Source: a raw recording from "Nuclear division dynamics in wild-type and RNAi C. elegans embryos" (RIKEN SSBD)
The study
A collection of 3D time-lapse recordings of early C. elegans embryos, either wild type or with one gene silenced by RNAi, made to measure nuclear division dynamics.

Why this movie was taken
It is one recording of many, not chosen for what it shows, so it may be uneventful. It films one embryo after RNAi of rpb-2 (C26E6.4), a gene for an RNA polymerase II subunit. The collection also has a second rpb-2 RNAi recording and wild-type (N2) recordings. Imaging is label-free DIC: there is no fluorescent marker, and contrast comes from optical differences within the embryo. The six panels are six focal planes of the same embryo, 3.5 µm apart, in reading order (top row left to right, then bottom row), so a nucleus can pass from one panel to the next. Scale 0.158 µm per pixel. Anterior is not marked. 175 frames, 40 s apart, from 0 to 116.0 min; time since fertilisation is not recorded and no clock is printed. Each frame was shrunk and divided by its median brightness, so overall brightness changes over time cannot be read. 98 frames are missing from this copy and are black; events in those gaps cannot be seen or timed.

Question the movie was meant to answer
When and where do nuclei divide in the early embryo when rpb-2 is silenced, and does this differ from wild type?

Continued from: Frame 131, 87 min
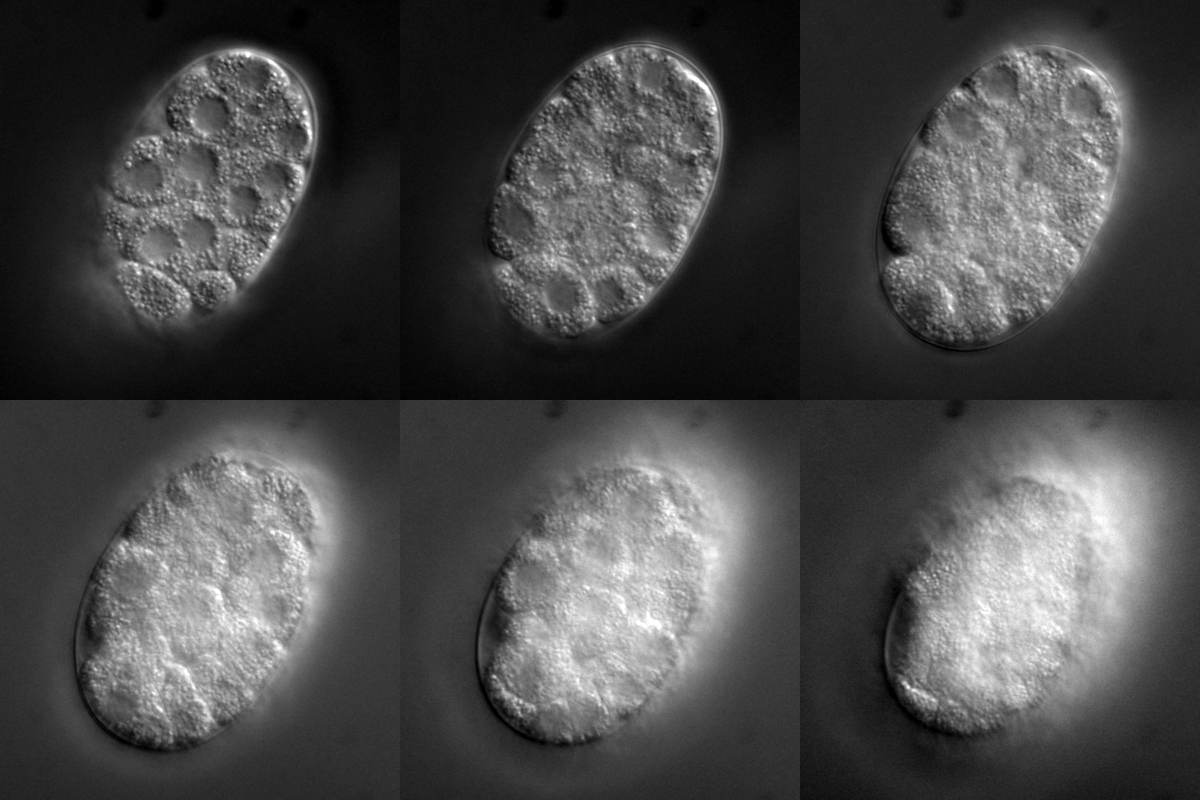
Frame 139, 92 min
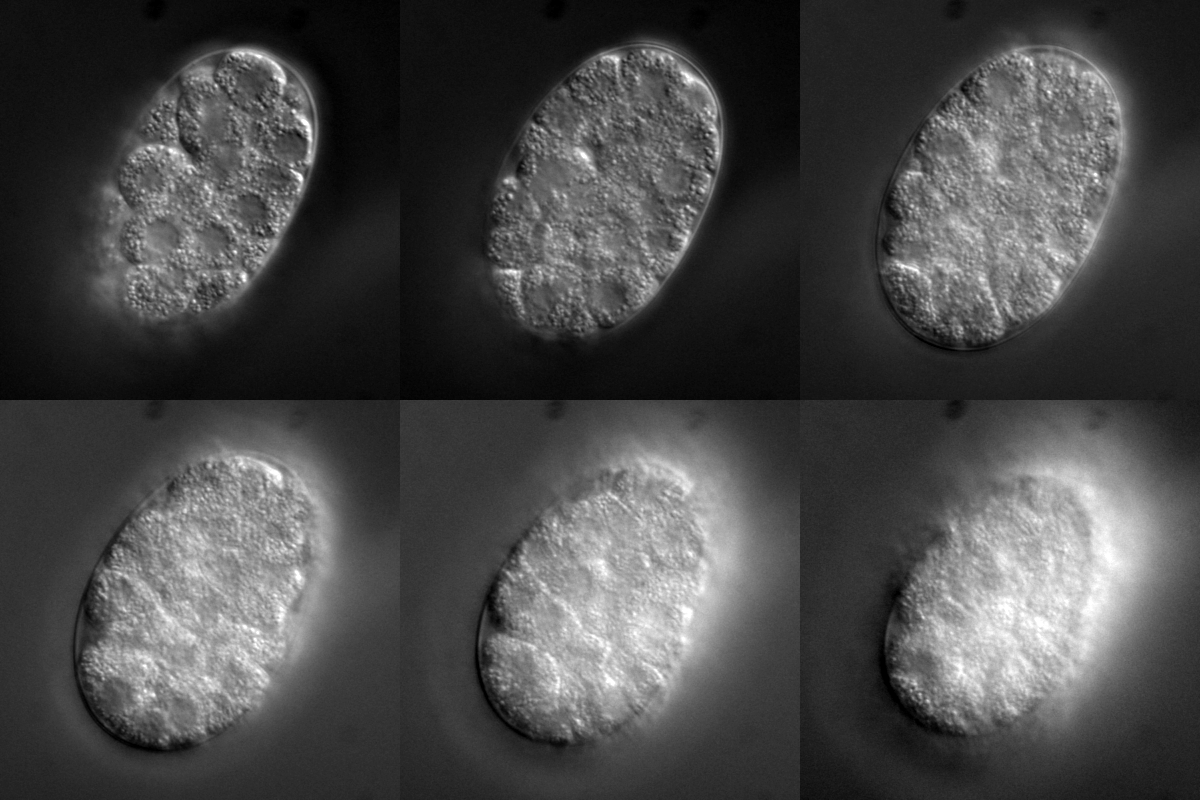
AB descendants are starting their next round of mitosis, led by shallow cells in the anterior half. Between 87 and 91 min the nucleus of one central AB cell disappeared and that of a more anterior neighbour lost its sharp outline, becoming an elongated clear patch by 92 min. This fits envelope breakdown and spindle assembly. Deep clefts now surround these cells, probably because mitotic rounding raises cortical tension. Several neighbours keep round nuclei, so synchrony has loosened. Entry comes about 24–28 minutes after the last AB mitosis, against 18–20 before; wild-type cycles also lengthen, so this gives no clear evidence of an rpb-2 effect.

At the posterior end, new straight boundaries separate the deeper cells, and a clear patch in the deepest plane fits a re-forming nucleus, supporting completion of the earlier divisions there. The two probable Ea daughters keep round nuclei side by side in the second plane and stay at the embryo's flank, within about 6 µm of its outline. The clefts nearby could be mistaken for ingression, but neither cell has sunk inward about 10 minutes after the division, so early division without ingression is gaining support.

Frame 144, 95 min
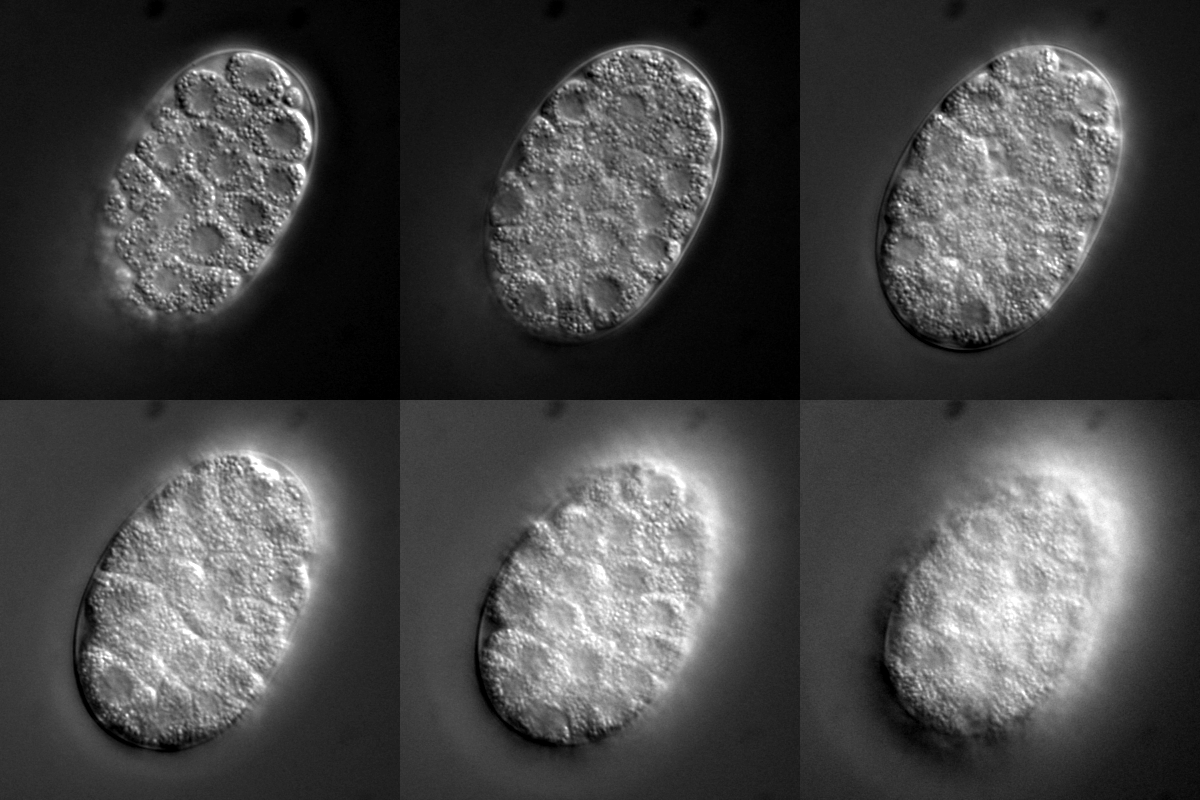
The AB mitotic wave has spread, and the cells that entered first are now completing division. The anterior AB cell with the elongated clear patch gave way by 94–95 min to smaller cells. One now has a round, granule-free nucleus beside the anterior-pole cell, as expected of a daughter rebuilding its envelope. The large, bulging mid-embryo cell also gave way to smaller cells with vague clear patches, and its posterior neighbour's round nucleus became irregular, suggesting later mitotic entry. Cells along the opposite flank keep round nuclei, some perhaps still premitotic.

The deepest clefts have shallowed, probably as cortical tension falls and adhesion flattens the daughters. In the deeper planes, several round nuclei have become distinct among smaller cells, fitting nuclear reassembly after divisions there too, though I cannot pair sisters or give a reliable cell count.

Division machinery therefore still works despite rpb-2 RNAi. The two probable Ea daughters keep interphase nuclei at the flank while AB divides, about 40 minutes after E's division. Wild-type Ea and Ep would have ingressed by now, so failed ingression is becoming the likelier reading, though the identities rest on position.

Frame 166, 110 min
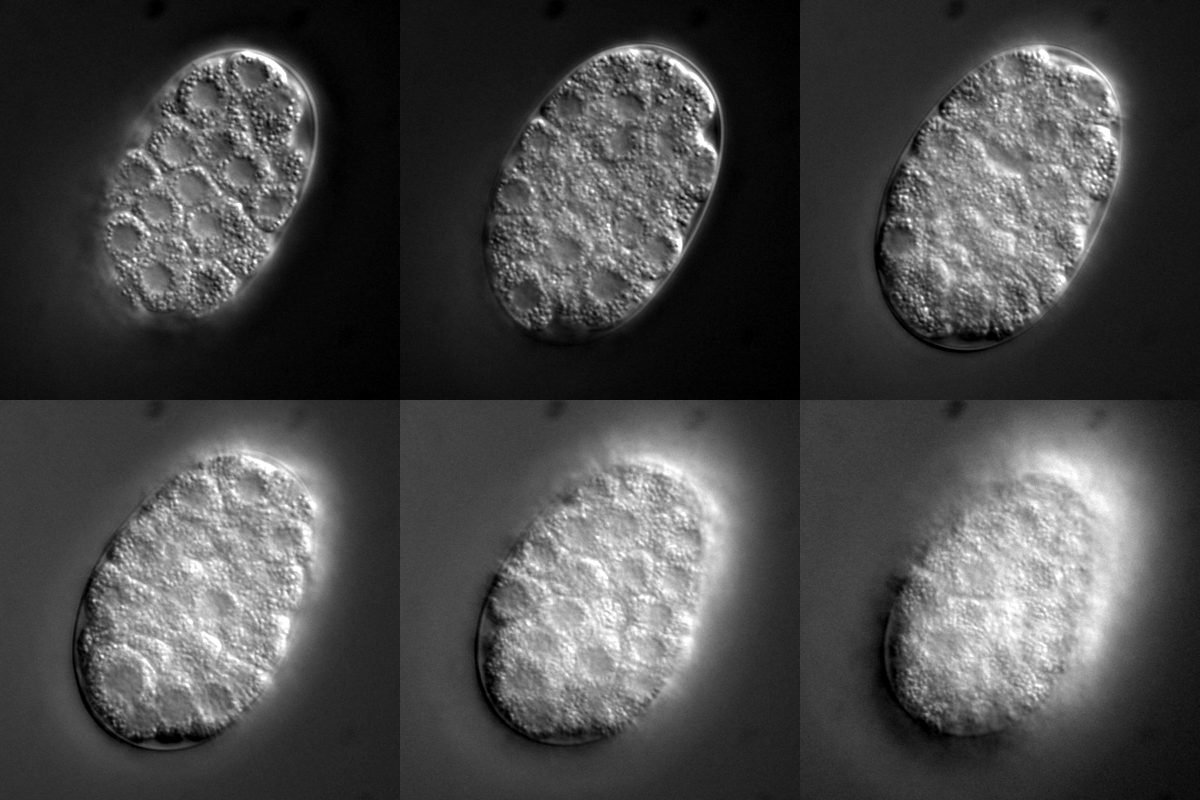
The AB descendants have left mitosis and returned to interphase, while a few cells in the posterior half appear to follow a separate division schedule. By 98–103 min most shallow cells had re-formed round, granule-free nuclei. At 110 min these remain intact, and the cells pack as a mosaic of close-fitting polygons. About 15–18 minutes after the AB wave, no second wave has begun, as expected if these cycles keep lengthening.

In the second plane, a central-posterior cell had a clear nucleus at 103 min but only a vague zone at 107 min, with a clear patch there by 110 min. Its flank neighbours also reorganised around a cleft at 107 min. This fits local mitosis, perhaps of MS descendants, although movement between planes could explain it.

A posterior cell in the fourth plane keeps a large nucleus with a sharp outline; its position continues that of the D candidate born by 67 min, so it is probably a slow-cycling D. The two probable Ea daughters still hold round nuclei in the second and third planes, within about 7 µm of the embryo's outline, and have not divided again for about 27 minutes. A notch also opened at the posterior pole, beside one of them, by 106–107 min. Wild-type gut precursors should be internal by now, so this supports a gastrulation defect, although the lineage is traced only by position.

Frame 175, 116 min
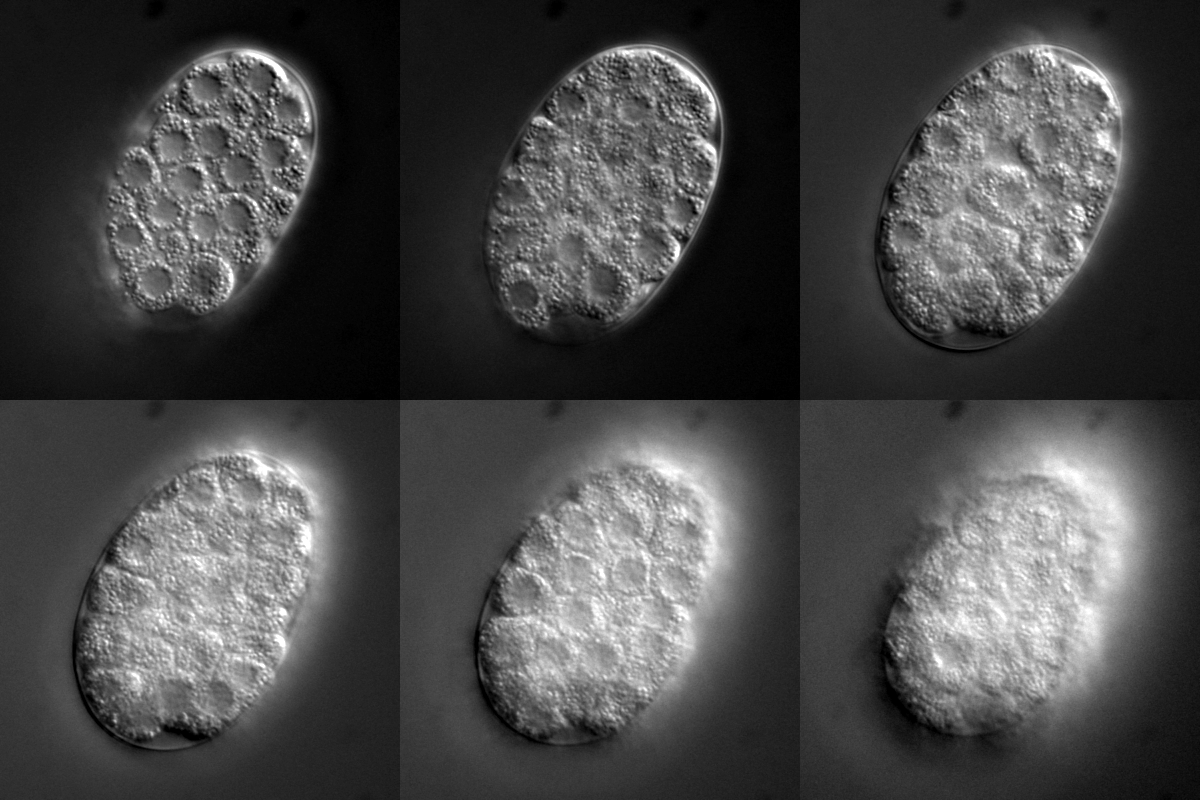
Most AB descendants stay in interphase as the recording ends, while a posterior cell has probably entered mitosis on its own schedule. The shallow AB nuclei remain round and sharp about 21–24 minutes after their last wave, so no new synchronous round has begun. The posterior cell's large nucleus in the fourth plane lost its outline around 113–114 min, leaving an irregular clear patch by 116 min. Envelope breakdown is likely, though a shift in depth could contribute. If so, this probable D cell was slow-cycling rather than arrested, about 46–50 minutes after its birth.

The notch at the posterior pole, already visible earlier, deepened from about 111 to 113 min across several planes. Mitotic rounding or a nearby division could cause it; it does not itself show ingression. In the third plane, clearly outlined cells now lie inside the embryo, so interior cells are present, but their lineage is unknown. The two probable Ea daughters remain superficial and undivided, one of them with the larger nucleus bordering the notch.

Across the movie, cleavage and nuclear reassembly continued despite rpb-2 RNAi. Early division of E's daughters, with no visible ingression of the Ea pair, is the best-supported effect. It matches what other work reports for embryos that fail to make gut (PMC4152275), but marked-lineage tracing would be needed to establish it.

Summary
The zygote cleaved through a largely maternal cell-cycle program, with PAR polarity and cell contacts probably making lineages differ in size, axis and pace. Joined pronuclei at 0 min led to an unequal division from 3–4 min. AB divided at about 16–19 min and P1 at 20–21 min, giving four cells with intact nuclei by 30 min. The AB pair divided at 31–33 min, EMS at 35–37 and P2 at 39–41. AB descendants then divided almost together by 47 and by 67 min, and in a looser wave at about 91–95 min. MS entered mitosis by 53 min; both MS and E had cleaved by 55 min, and C probably divided by 59. P3 probably divided into D and P4 at 63–67 min, and the MS daughters at 71–77. Probable Ea and Ep divided at 80–83 min, and Ea's two daughters stayed at the surface to the end. By 116 min most surface AB cells were in interphase, while probable D had entered mitosis. Nuclei kept disassembling and re-forming between divisions despite rpb-2 RNAi.

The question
Largely. Early divisions can be placed and ordered: P0 (3–4 min), AB before P1 (16–21), the AB pair, then EMS, then P2 (31–41). Their order and axes resemble published wild type. Later AB waves (43–47, 63–67, 91–95 min) are timed only within gaps. In wild-type recordings of the collection, nuclei re-form after comparable waves near 63 and 87–89 min, so AB here runs only slightly slow, which temperature could explain. The clear difference is in the gut lineage: probable Ea and Ep divided about 25–29 minutes after E, against 40–42 in published wild type, and without visible ingression of Ea or its daughters (PMC4152275). The MS daughters, by contrast, kept a near-normal cycle. This is probable rather than proven: cells were followed by position across gaps, Ep's daughters could not be paired, 98 frames are missing, RNAi efficacy was not measured, and Ea and Ep could not be identified securely in the wild-type recordings.

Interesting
1. AB intervals lengthened from about 14 minutes to 18–20, then roughly 24–28, and synchrony loosened. Wild-type recordings lengthen similarly, from about 16 to 25 minutes, so this slowing is not caused by rpb-2 RNAi. Maternal regulators or a rising nucleus-to-cytoplasm ratio might slow the clock without new transcription, or residual RPB-2 might suffice. The lengthening is fairly sure, the cause is not. Test: trace histone-tagged nuclei in wild type and after acute polymerase II depletion.

2. Nuclei became smaller as cells did: compare 30 min with the surface AB cells at 116 min, where two posterior cells, one a probable Ea daughter, keep larger nuclei. Limiting cytoplasm or import components may set nuclear size; slower cycles could allow longer growth. The overall trend is likely, but focal planes and cycle stage affect apparent size. Test: measure nuclear and cell volumes in 3D at matched stages, altering import.

3. E's daughters lost their long cycle, yet the two probable Ea daughters then stayed undivided at the surface for over 30 minutes, beside a posterior notch that appeared by 106–107 min and deepened after 111. Missing wee-1.1 transcription could explain the early division and missing gut fate the failed ingression; the notch could instead reflect mitotic rounding or a nearby division. Test: image membranes, myosin and an *end-1* reporter with lineage tracing, and ask whether restoring wee-1.1 in E lengthens the cycle without restoring ingression.

